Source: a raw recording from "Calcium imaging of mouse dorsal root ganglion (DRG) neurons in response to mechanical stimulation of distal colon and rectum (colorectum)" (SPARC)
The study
The authors image dorsal root ganglia (T12 to S1) still connected to the mouse colorectum ex vivo, in Krebs solution at 32–34°C, to characterise how colorectal sensory neurons respond to mechanical and chemical stimuli and where those neurons lie.

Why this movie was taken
It is one of many recordings, made to collect responses of single neurons ganglion by ganglion; it was not chosen for what it shows and may be uneventful. S1 ganglion, female, 29.7 weeks, saline group. VGLUT2 neurons express GCaMP6f (brighter when calcium rises); widefield. Only a small share of a ganglion's neurons serve the colon. The stimulus, read from the file name, is probably graded distension (steps from 15 to 60 mmHg); onset times are not recorded. Top panel: fluorescence as deposited, reduced in size. Bottom: the same field, aligned, showing each spot's rise over baseline relative to its surroundings (black none, white 5%), lightly smoothed in space and time. It hides field-wide changes; focus shifts, movement or debris can light it up, and rings or crescents appearing when the tissue shifts are probably dust. 175 frames, about 35 s (timed from this mouse's other recordings); one frame in 12 kept, so brief events can be missed. Scale not recorded.

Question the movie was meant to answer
Do any neurons in this ganglion change their calcium signal during the recording, and if so which, when and how?

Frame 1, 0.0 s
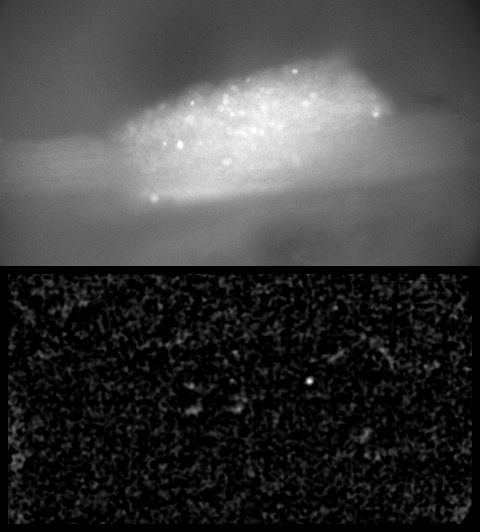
This is a whole S1 dorsal root ganglion, a packed swelling of sensory cell bodies with a paler nerve or root bundle running along and beyond it. Each neuron is pseudounipolar: one branch reaches a peripheral target and the other enters the spinal cord. S1 afferents supply the colorectum through the pelvic nerve, but also other pelvic organs, skin and muscle, so few of these cells should answer the colon. When distension stretches the wall, mechanosensitive endings fire; spikes that invade the soma open voltage-gated calcium channels, and GCaMP6f brightens within a fraction of a second and fades more slowly. Graded pressure would test which neurons respond, at what threshold, and whether they adapt.

At the start the ganglion is mostly quiet. Many VGLUT2 somata glow steadily, and the brightest cells do not stand out in the rise map, so their brightness probably reflects expression, depth or sustained calcium load rather than a new response. The exception is one compact, soma-sized spot within the ganglion, toward its blunt end, already above its baseline. It is probably a neuron with raised calcium, from spontaneous firing or a stimulus already under way; a falling signal would support that. The fainter paired patches and edge streaks fit slight tissue movement better.

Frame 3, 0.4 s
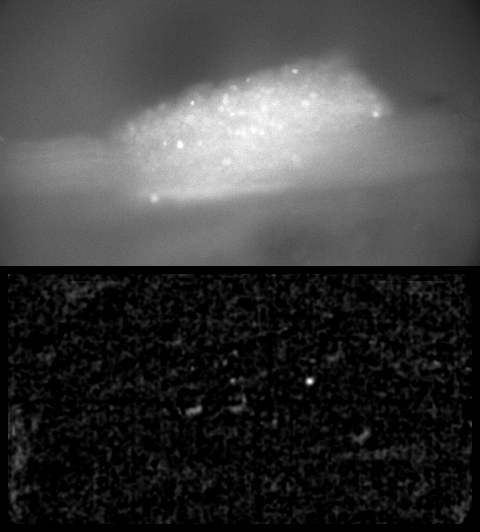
The same single neuron holds its calcium above baseline, and no other cell clearly joins it. Its soma-sized spot stays in place at nearly the same strength through 0.4 s, with neither a clear further rise nor a decay. GCaMP6f would be expected to begin dimming over a few tenths of a second after a single spike in many neurons, so a plateau suggests continued firing or slow calcium clearance in a large sensory soma. The interval is short and the map is smoothed in time, so these cannot be separated, and only a later fall would rule out a fixed bright particle or focus offset.

The streaks along the ganglion's blunt end fade, as expected if the tissue is settling. The curved patch over the nerve bundle now looks like part of a ring, so it is probably dust revealed by a shift. Nothing yet suggests a distension step recruiting afferents.

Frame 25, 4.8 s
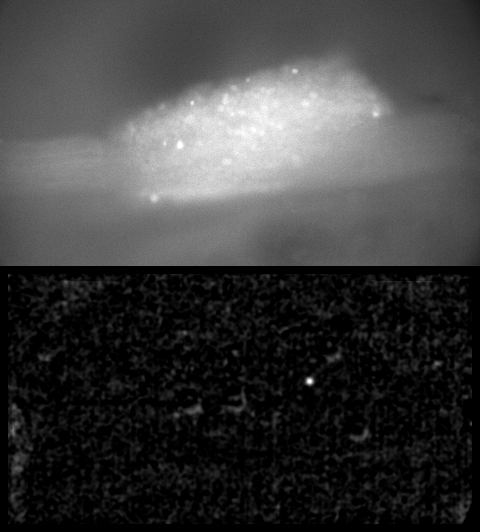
The first neuron, near the blunt end, releases much of its calcium load and then recharges, which makes it a firing sensory cell rather than the fixed particle left open earlier. Its soma holds about 6% above its surroundings to 1.2 s, falls to under 2% by 2.8 s, begins recovering soon after 3.0 s and is fully bright again by 4.6 s, all in the same place. The crescents elsewhere do not fade and return with it, so refocusing is an unlikely cause. The fall fits calcium clearance plus sensor decay: in this preparation GCaMP6f usually returns to baseline within 1 to 2 s [PMC6513768]. The slow climb suggests a train of spikes adding calcium, although smoothing stretches both phases.

A second site becomes active near the tapered end. A compact spot at one edge of the ganglion's brightest soma is absent to 2.6 s, strongest at 3.8 s and fading by 4.8 s. Only that edge brightens while the opposite edge and the soma itself stay steady, and the tissue is still, so a small cell lying against the bright soma has probably fired a short train. Neither change coincides with tissue movement, so ongoing, perhaps spontaneous, activity is the simplest reading.

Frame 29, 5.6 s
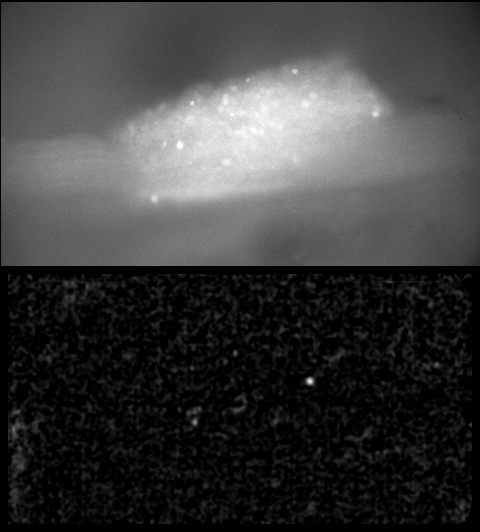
The first neuron stays calcium-loaded, the cell against the brightest soma falls silent, and a further neuron may be starting. The first cell, near the blunt end, slips only slightly from its peak, so calcium entry is probably still offsetting clearance. The spot on the edge of the brightest soma is gone by 5.4 s, which completes its short bout.

The newcomer, which I will call the second neuron, lies toward the tapered end, a couple of soma widths from the brightest soma. It is absent at 5.0 s, barely detectable at 5.4 s and a compact, weaker spot at 5.6 s, a rise that suits a spike train reaching the soma. It emerges beside a crescent that is itself changing, so growth in place and later decay are still needed.

The whole ganglion shifts slightly at 5.0 s, just before that onset. Filling the colorectum could tug the ganglion through its nerve, and a second recording of this ganglion shifts at the same time, so this may mark the first pressure step. The second neuron's onset within half a second would fit a distension response, but one coincidence is weak evidence.

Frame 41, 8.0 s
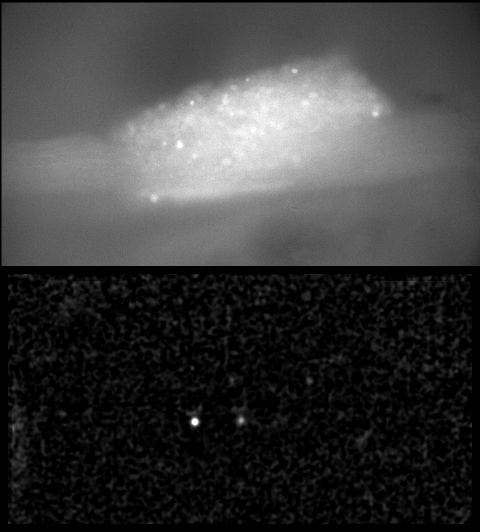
The second neuron is now strongly active, a third is probably joining it, and the cell against the brightest soma fires again while the first winds down. The second cell is a real responder: its calcium climbs to the top of the map's range by 6.0 s and holds there, and its soma stands out in the raw fluorescence, nearly 10% above its surroundings. That level stays almost flat from 6.4 to 8.0 s, which suggests sustained firing.

The first neuron dips near 6.3 s, recovers at 6.8 s, then falls to about a third of its peak by 8.0 s, so it probably fires in separate bouts, independently of the second. The spot on one edge of the brightest soma returns at about 6.2 s, peaks near 7.1 s and is nearly gone by 8.0 s. A weaker, more diffuse spot, possibly a deeper soma, appears mid-ganglion at about 7.5 s and strengthens by 8.0 s; it lies close to a crescent, so it needs to persist.

The ganglion stays displaced throughout, as it would under maintained distension. The second neuron's sustained discharge fits that, but cells rising and falling at other times look unrelated to it.

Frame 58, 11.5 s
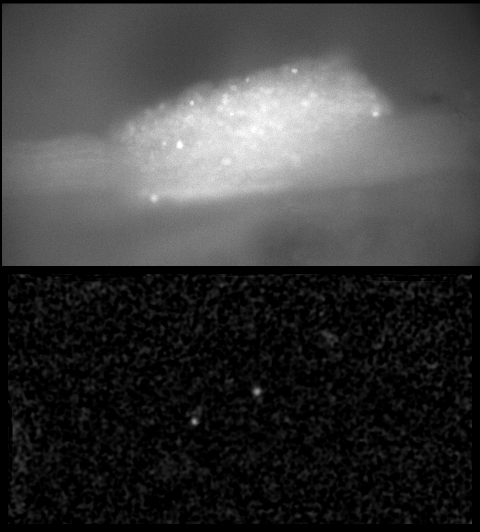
The second neuron is now winding down, the third is finishing, and a fourth starts. Near the tapered end, the second cell holds its calcium until about 9.3 s, then loses it, falling by a third by 10 s and to a weak spot by 11.5 s. Some three to four seconds near its peak fits a prolonged spike train, with clearance overtaking calcium entry once firing slows or stops.

The mid-ganglion spot peaks at about 8.4 s near 4% and then decays in one place to a trace by about 10.5 s, a brief, weaker neuronal response. The first neuron drops to baseline by about 9.3 s.

The fourth neuron, near the centre, is absent at 10.9 s, faint at 11.1 s and compact by 11.3 s, before the tissue next moves, so movement did not create it.

The ganglion slips partly back at 10.1 s and is displaced further at 11.5 s. If the displacement at 5.0 s was a pressure step, the step lasted about 5 s, the duration used in earlier work with this preparation [PMC6513768], and a stronger one has just begun. The second neuron's calcium starts to fall slightly before that release, and the fourth rises slightly before the new step.

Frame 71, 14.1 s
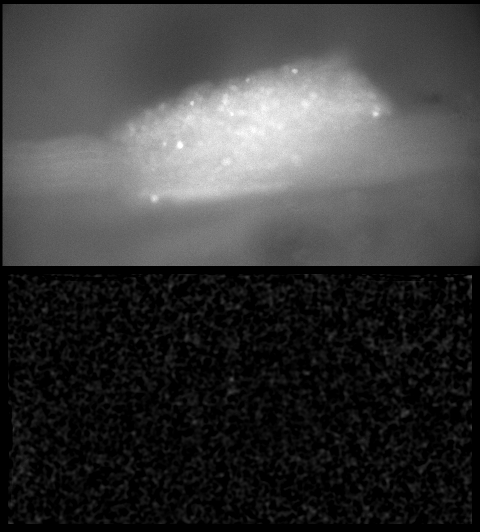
The ganglion grows quieter as the second and fourth neurons clear their calcium, while the cell against the brightest soma gives a weak new bout. The fourth cell, near the centre, peaks close to 4% at 11.9 s and is nearly lost by 12.9 s, always in one place and with no crescents around it. A rise and fall within about two seconds suits a short spike train, far briefer than the second neuron's bout. That second cell, near the tapered end, continues its decline to a residue of about 1% by 12.9 s, as expected if firing has stopped and pumps are removing the remaining calcium.

The compact spot on one edge of the brightest soma reappears at about 12.5 s, is strongest near 12.9 s and fades by 14.1 s. The first neuron shows at most a faint, brief rise around 12 s. A diffuse patch toward the blunt end is too weak to call a deeper soma.

The ganglion stays in the position it took at 11.5 s, so pressure is probably still applied. Yet the second neuron does not fire again although the displacement is larger than before, which is not how an afferent graded with pressure should behave.

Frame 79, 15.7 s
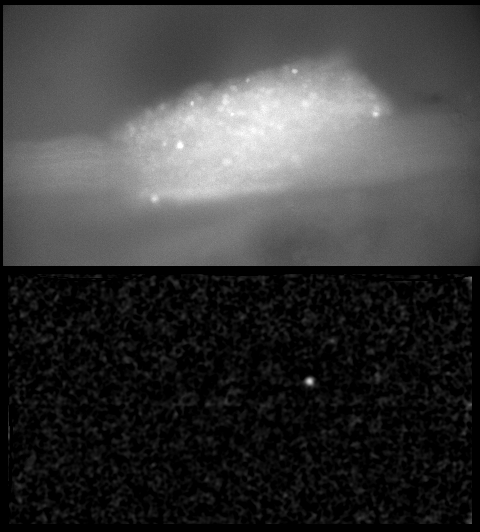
A neuron in the half of the ganglion toward the blunt end starts a rapid calcium rise, while the small cell against the brightest soma gives another weak bout. The first of these is indistinguishable from background at 15.1 s, clear at 15.5 s and stronger at 15.7 s, compact and fixed in place. No strong crescents appear with it, so calcium entry during a spike train is much likelier than movement. The signal is still climbing, so firing has probably not stopped.

Its centre coincides with the first neuron's, so this is a new bout of that cell after about six seconds of near rest. The onset is steeper than its recovery around 4 s, perhaps because it now fires faster.

The spot at the edge of the brightest soma returns from about 14.5 s and is strongest near 15.1 s, so the ganglion is not completely silent before the first neuron restarts.

The ganglion has been displaced since 11.5 s with no clear new step here. The first neuron therefore begins some four seconds into a probable hold of pressure, which favours intermittent firing over a response to its onset.

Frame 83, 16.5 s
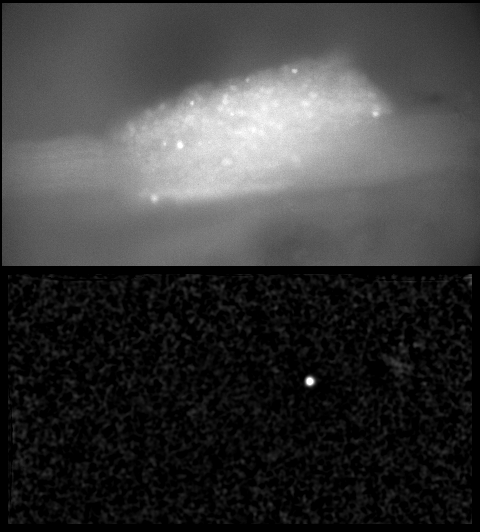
The first neuron keeps loading calcium and reaches the strongest response it has shown. Its soma brightens steadily from 15.7 s to the top of the map's range by about 16.1 s, and in the raw fluorescence it continues to nearly 10% above its surroundings by 16.5 s, without moving. Continued growth after onset suggests that more spikes are reaching the soma and calcium entry is outpacing clearance, rather than one spike followed by decay.

Its calcium rises at roughly 7% per second, about twice the rate of its earlier recovery, and to a higher level. In this preparation the accumulated signal tracks firing rate within a cell [PMC6513768], so faster firing is a reasonable guess.

The spot on the edge of the brightest soma fades through this interval. No neighbour of the first neuron brightens with it, so its activity does not visibly spread.

The ganglion slips partly back at 16.5 s, about five seconds after its last displacement, as expected if a pressure step has ended. The first neuron is then at its height, so it is not simply following that step.

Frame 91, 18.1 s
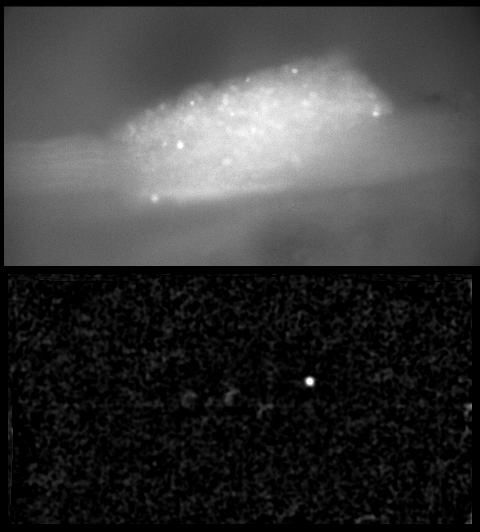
The first neuron stays calcium-loaded for the whole interval, and no other neuron joins it. Its soma holds nearly 10% above its surroundings until about 17.5 s, then sags slightly, still compact and fixed in place. Continued spiking is probably replacing most of the calcium that pumps remove, since without it this cell lost most of its signal within about a second and a half; a small loss late in the hold would fit firing that slows a little.

The ganglion rests near its released position until 17.9 s, so the neuron stays fully active while distension is probably relaxed. That argues against a slowly adapting afferent reporting maintained pressure and fits spontaneous firing or another input better.

At 18.1 s the whole ganglion shifts again, farther than before, and faint crescents form mid-ganglion. This probably marks a third, stronger pressure step just beginning; the crescents themselves are displaced dust rather than new responders. The diffuse patch toward the blunt end is lost by 17.1 s, which supports not calling it a response.

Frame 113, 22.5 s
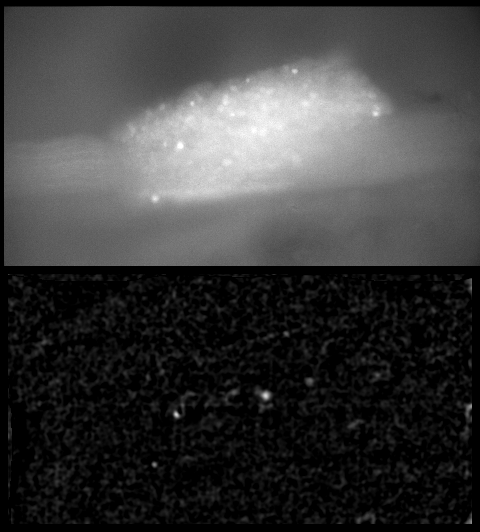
The first neuron gradually unloads its calcium while the cell against the brightest soma becomes active and a mid-ganglion neuron starts a response. The first cell sags from about 8% to 7% by 20.3 s, then declines to a faint spot near 3.5% by 22.5 s, as expected when a long spike train slows or stops.

The compact spot at one edge of the brightest soma rises from about 18.5 s and holds from 18.9 s. It lags the ganglion's shift at 18.1 s by about 0.4 s, and the soma's opposite edge stays unchanged, so calcium is likelier than displacement. By contrast, the spot on the bright soma at the ganglion's lower edge follows the shift directly.

The newcomer mid-ganglion emerges after 20.3 s, is strong by 21.5 s and holds to 22.5 s. It is centred apart from both the third and fourth neurons, so I count it as a fifth; its dimmer shoulder lies where the fourth was, which may be weakly active too.

The ganglion remains displaced, probably under the third pressure step. The cell at the brightest soma is active through this hold, while the fifth starts about two seconds late, so only the former looks timed to pressure.

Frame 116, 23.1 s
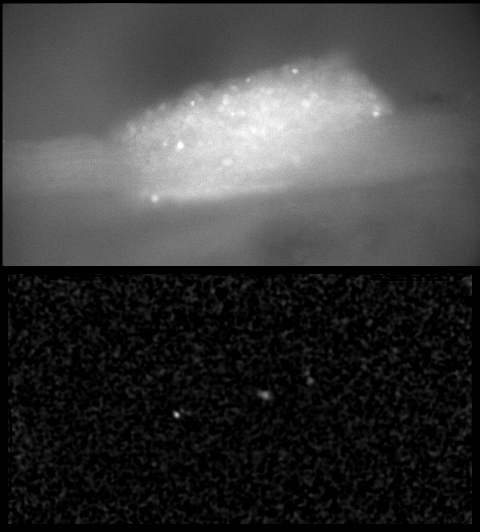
The fifth, mid-ganglion neuron winds down as the ganglion slips back. Its spot holds at 22.7 s, then weakens through 22.9 s and is dim and diffuse by 23.1 s. Slowed firing would let pumps and buffers outpace calcium entry, but the crescents vanish over the same 0.4 s, so refocusing may account for part of the drop. Its survival without them supports a real response. The first neuron stays only faintly raised, consistent with the slow end of clearance.

The same movement separates the two spots near the tapered end. The one on the bright soma at the ganglion's lower edge fades with the crescents, as displacement predicts. The one against the brightest soma persists, compact and only slightly weaker, as expected of calcium that takes time to clear.

The backward slip comes about five seconds after the ganglion was displaced at 18.1 s, so it probably marks the end of the third pressure step. No new cell is recruited at this release.

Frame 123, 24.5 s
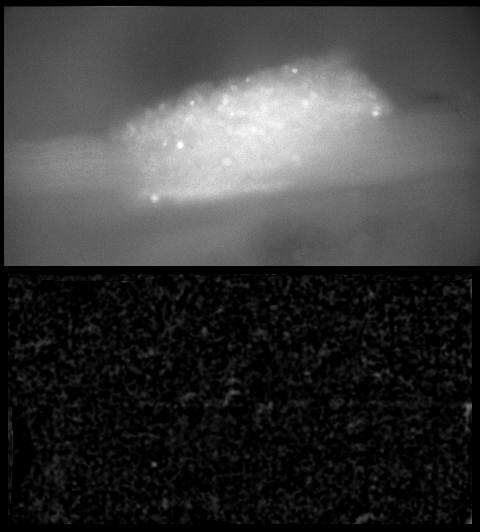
The ganglion returns to quiet as the remaining raised cells clear their calcium. The fifth, mid-ganglion neuron keeps dimming through 23.5 s, is a trace at 23.7 s and is nearly lost in noise by 24.1 s. No crescents change during this decline, so it supports real clearance by pumps and buffers after firing slows, rather than refocusing alone. The first neuron's residue sinks below 1%, completing its slow recovery.

The spot against the brightest soma fades smoothly over about a second after the ganglion slipped back and is almost gone by 24.1 s. A gradual loss in place, with the tissue still, suits a small cell that stopped firing when pressure was probably released.

At 24.5 s the whole ganglion shifts again, about as far as at 18.1 s or slightly farther: mid-ganglion crescents return abruptly, along with a weak spot on the bright soma at the lower edge, which follows displacement. This probably marks the fourth pressure step. No neuron brightens in the same instant, but an afferent response would need a few tenths of a second to become visible.

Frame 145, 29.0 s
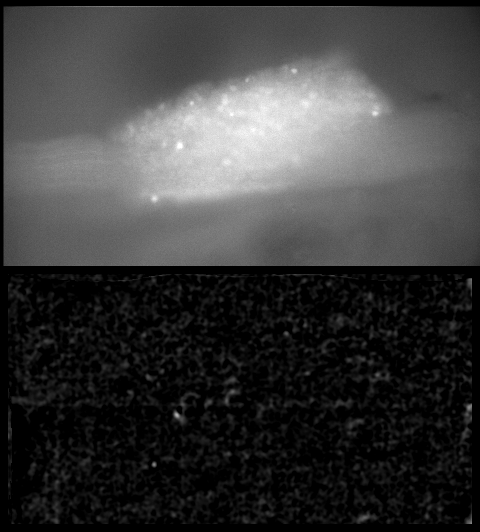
The cell against the brightest soma enters a sustained bout near the tapered end while the ganglion is held displaced. Its spot is absent at 24.5 s, rises from about 25.1 s, is clear by 25.9 s, strongest around 27.8 s and only slightly weaker at 29.0 s. The mid-ganglion crescents are established by 25.3 s and then change little, and only one edge of the bright soma gains fluorescence while the opposite edge stays level. Calcium held up by continued firing therefore fits better than displacement of the bright cell. A dimmer skirt along the soma could be another source or scattered light. The lower-edge soma's spot strengthens with the crescents and then holds, which suggests displacement there.

The bout begins a little over half a second after the shift at 24.5 s and resembles this cell's response to the shift at 18.1 s. A mechanosensitive afferent driven by stronger distension is plausible, although its bouts before the first shift show that it also fires without one.

A faint point appears beside the first neuron's position from about 27 s. The first neuron and the second stay silent, so no group is recruited.

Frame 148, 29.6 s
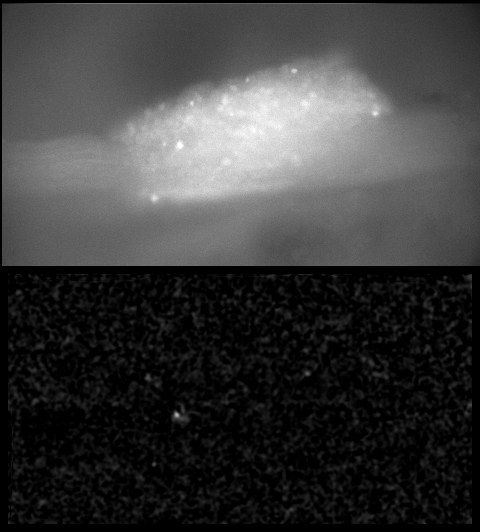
The cell against the brightest soma keeps its calcium raised as the ganglion slips back. The displacement that began at 24.5 s ends at about 29.4 s, again after some five seconds, which probably marks release of the fourth pressure step. The mid-ganglion crescents fade almost completely and the spot on the lower-edge soma weakens, as expected of displacement, whereas the spot against the brightest soma barely changes.

This separation supports a real calcium signal, as it did around 23 s. The lag after release is expected, because calcium already in the soma takes a second or so to clear even if firing stops at once. The spot's dimmer skirt along the bright soma persists too; a second source there or residual misalignment could produce it.

A faint point close to the first neuron, in the half toward the blunt end, persists but is still weak. No group of afferents is recruited or released together.

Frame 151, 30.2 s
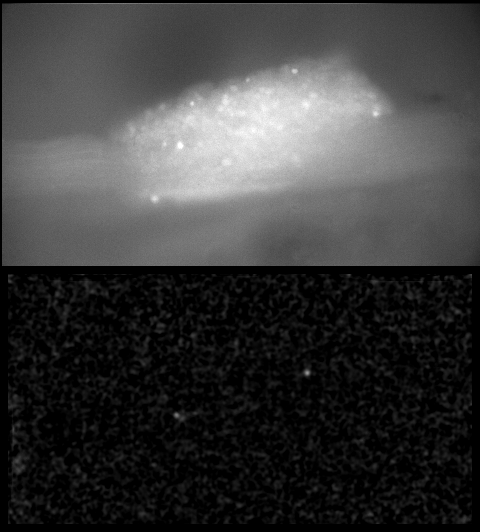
A sixth neuron raises its calcium close to the first, while the cell against the brightest soma loses its signal. The faint point in the half toward the blunt end strengthens through 30.0 s to a compact, moderate spot at 30.2 s, about 3% above its surroundings. It is centred roughly a soma's width from the first neuron, whose own position stays at baseline, so this is probably a neighbour rather than a new bout of the first cell. It grows in place as the last movement traces disappear, so calcium entry during spiking is likelier than displacement.

The spot near the tapered end starts to dim within half a second of the ganglion slipping back at 29.4 s. A cell that stopped firing on release of pressure would clear its calcium in this way, as this one did after 23 s.

The sixth neuron rises when distension has probably ended, so it is not signalling a maintained pressure; spontaneous firing or another input is the simpler reading.

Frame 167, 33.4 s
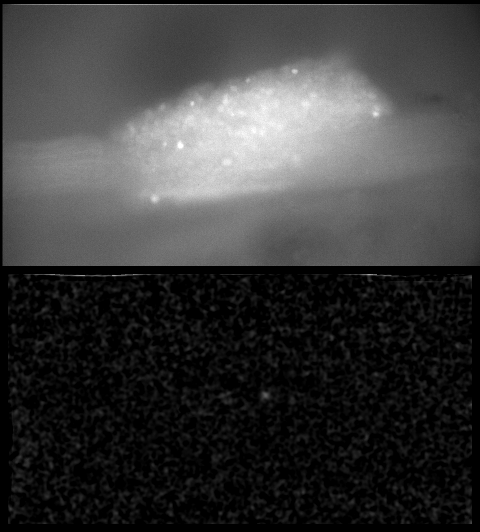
The sixth neuron's bout subsides quickly, and the fifth starts to raise its calcium again. The sixth, close to the first neuron, drops from a moderate spot at 30.2 s to a trace by about 31 s, as expected of a short spike train that adds little calcium for pumps to clear. A faint spot at the same place around 32.4 to 33.0 s may be a few more spikes.

The central spot is barely detectable at 32.4 s, uncertain at 32.8 s and compact but weak at 33.4 s. Its centre matches the cell active around 22 s, so it is the fifth neuron rather than the fourth. The field shifts slightly during its rise, but no crescents appear, so calcium is likelier than movement.

Near the tapered end, the cell against the brightest soma clears its calcium by about 31.5 s. The dimmer signal along another side of that soma outlasts it to about 32.2 s and then fades, which makes the spot seem to slide; a further small source or residual misalignment could explain that remainder.

These weak, unsynchronised events come after the probable pressure steps have ended, so they look spontaneous.

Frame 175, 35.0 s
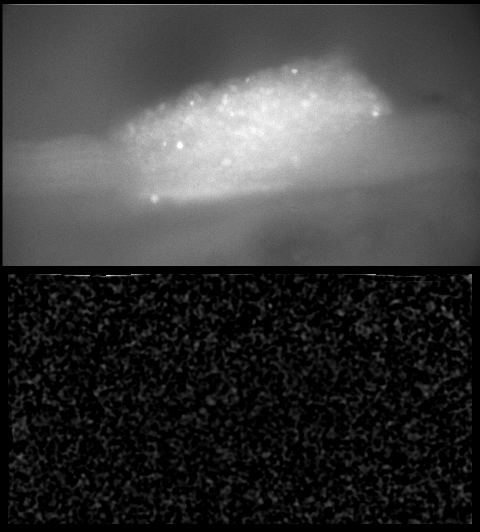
The fifth neuron reaches a modest peak and then loses most of its signal, so the ganglion ends with no cell clearly active. Its soma stays weakly raised from 33.4 s, wavers at 33.8 to 34.0 s, is brightest at 34.2 to 34.4 s, and is almost gone by 34.8 s, always in one place. This fits a short spike train. A weaker point toward the blunt end, at the sixth neuron's position, brightens alongside it and also fades by 34.8 s. The shared loss could mean the two slowed together, but a small focus change could dim both. Noise is higher in the last frame, so a weak residue could be hidden.

Across the recording, the first and second neurons give the strongest calcium bouts, the cell against the brightest soma fires most often, and the third to sixth are weaker responders. The ganglion itself was displaced in four holds of about five seconds, probably the pressure steps. Only the cell against the brightest soma was active through the last two holds, and it fired at other times too; the rest favour independent, perhaps spontaneous, firing. A colonic target cannot be assigned.

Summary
S1 sensory neurons carry signals from pelvic organs, skin and muscle. Spikes reaching a soma let calcium in and brighten GCaMP6f, and pumps and buffers then clear it. Most VGLUT2 somata in this ganglion showed no detectable change.

The first neuron, toward the blunt end, was active at the start, fell by 2.8 s, recovered by 4.6 s and was quiet by 9.3 s. It rose again at 15.3 s, peaked near 10% from 16.3 to 17.5 s and declined slowly to baseline by about 25 s. The second, toward the tapered end, rose from 5.4 s, held near 10% from 6.4 to 9.3 s and was almost cleared by 12.9 s. A small cell against the brightest soma fired near 3–5, 6–8, 12–14 and 14.5–16.5 s, then for longer at 18.5–24 and 25–31 s.

Weaker responders were a third neuron mid-ganglion (7.5–10.5 s), a fourth near the centre (11.1–12.9 s), a fifth just beside the fourth (20.5–24 s and again from 32.4 s) and a sixth beside the first (strongest at 30.2 s). No cell was clearly active at 35.0 s.

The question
Answered for which and when, but not for cause. About seven sites changed their calcium. The first neuron's two strong episodes share one position. The second gave one prolonged bout, also plain in the raw fluorescence. The spot against the brightest soma is not displacement: that edge brightens while the opposite edge stays level, including when the tissue is still. The third to sixth are probable, weaker neurons.

Pressure was not recorded, but the whole ganglion was displaced in four holds of about five seconds: 5.0–9.9, 11.5–16.3, 18.1–22.9 and 24.5–29.4 s, the last two the largest. A second recording of this ganglion shifts at the same times, a labelled distension recording of another ganglion shows the same staircase, and a shear-flow recording shows none. Earlier work used 5 s steps of 15, 30, 45 and 60 mmHg [PMC6513768]. These holds are therefore probably the pressure steps.

Against them, the first neuron starts late in the second hold and stays high after release. The second starts within half a second of the first hold but ignores stronger ones. The cell against the brightest soma is active through holds three and four and clears after each, yet also fired before any step. None is proven to serve the colon.

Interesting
1. The cell against the brightest soma could be a high-threshold afferent with ongoing activity; in earlier work 45.5% of S1 colorectal afferents were high-threshold muscular [PMC6513768]. But in the second recording it fires between holds and is quiet in the fourth, so spontaneous bouts may have coincided with steps. Confidence is low. The fifth neuron is another candidate: in that recording it is silent in the first two holds and fires repeatedly during the last two, whereas here it fires once in the third and again after release. Repeated steps in shuffled order, with pressure recorded, would decide.

2. The clearest responders were inconspicuous at rest, while the steadily bright somata gave no convincing response. The bright cells may express more sensor, carry high resting calcium or be unhealthy. The contrast is moderately certain, its cause unknown, and a percentage map favours dim cells. High-potassium challenge and ratiometric calcium measurement would test it.

3. Strong activity in one soma did not visibly recruit its neighbours: the sixth neuron showed no rise during the first neuron's peak, although scattered light and the local background correction could hide a small one. Colonic inflammation in mice increases gap-junction coupling between satellite glia and the excitability of neurons [PMC4602093]; this saline-group ganglion may have little such coupling. Confidence is moderate for strong spread, low for weak coupling. Stimulating single somata, with and without gap-junction blockers, in saline and inflamed mice would test it.

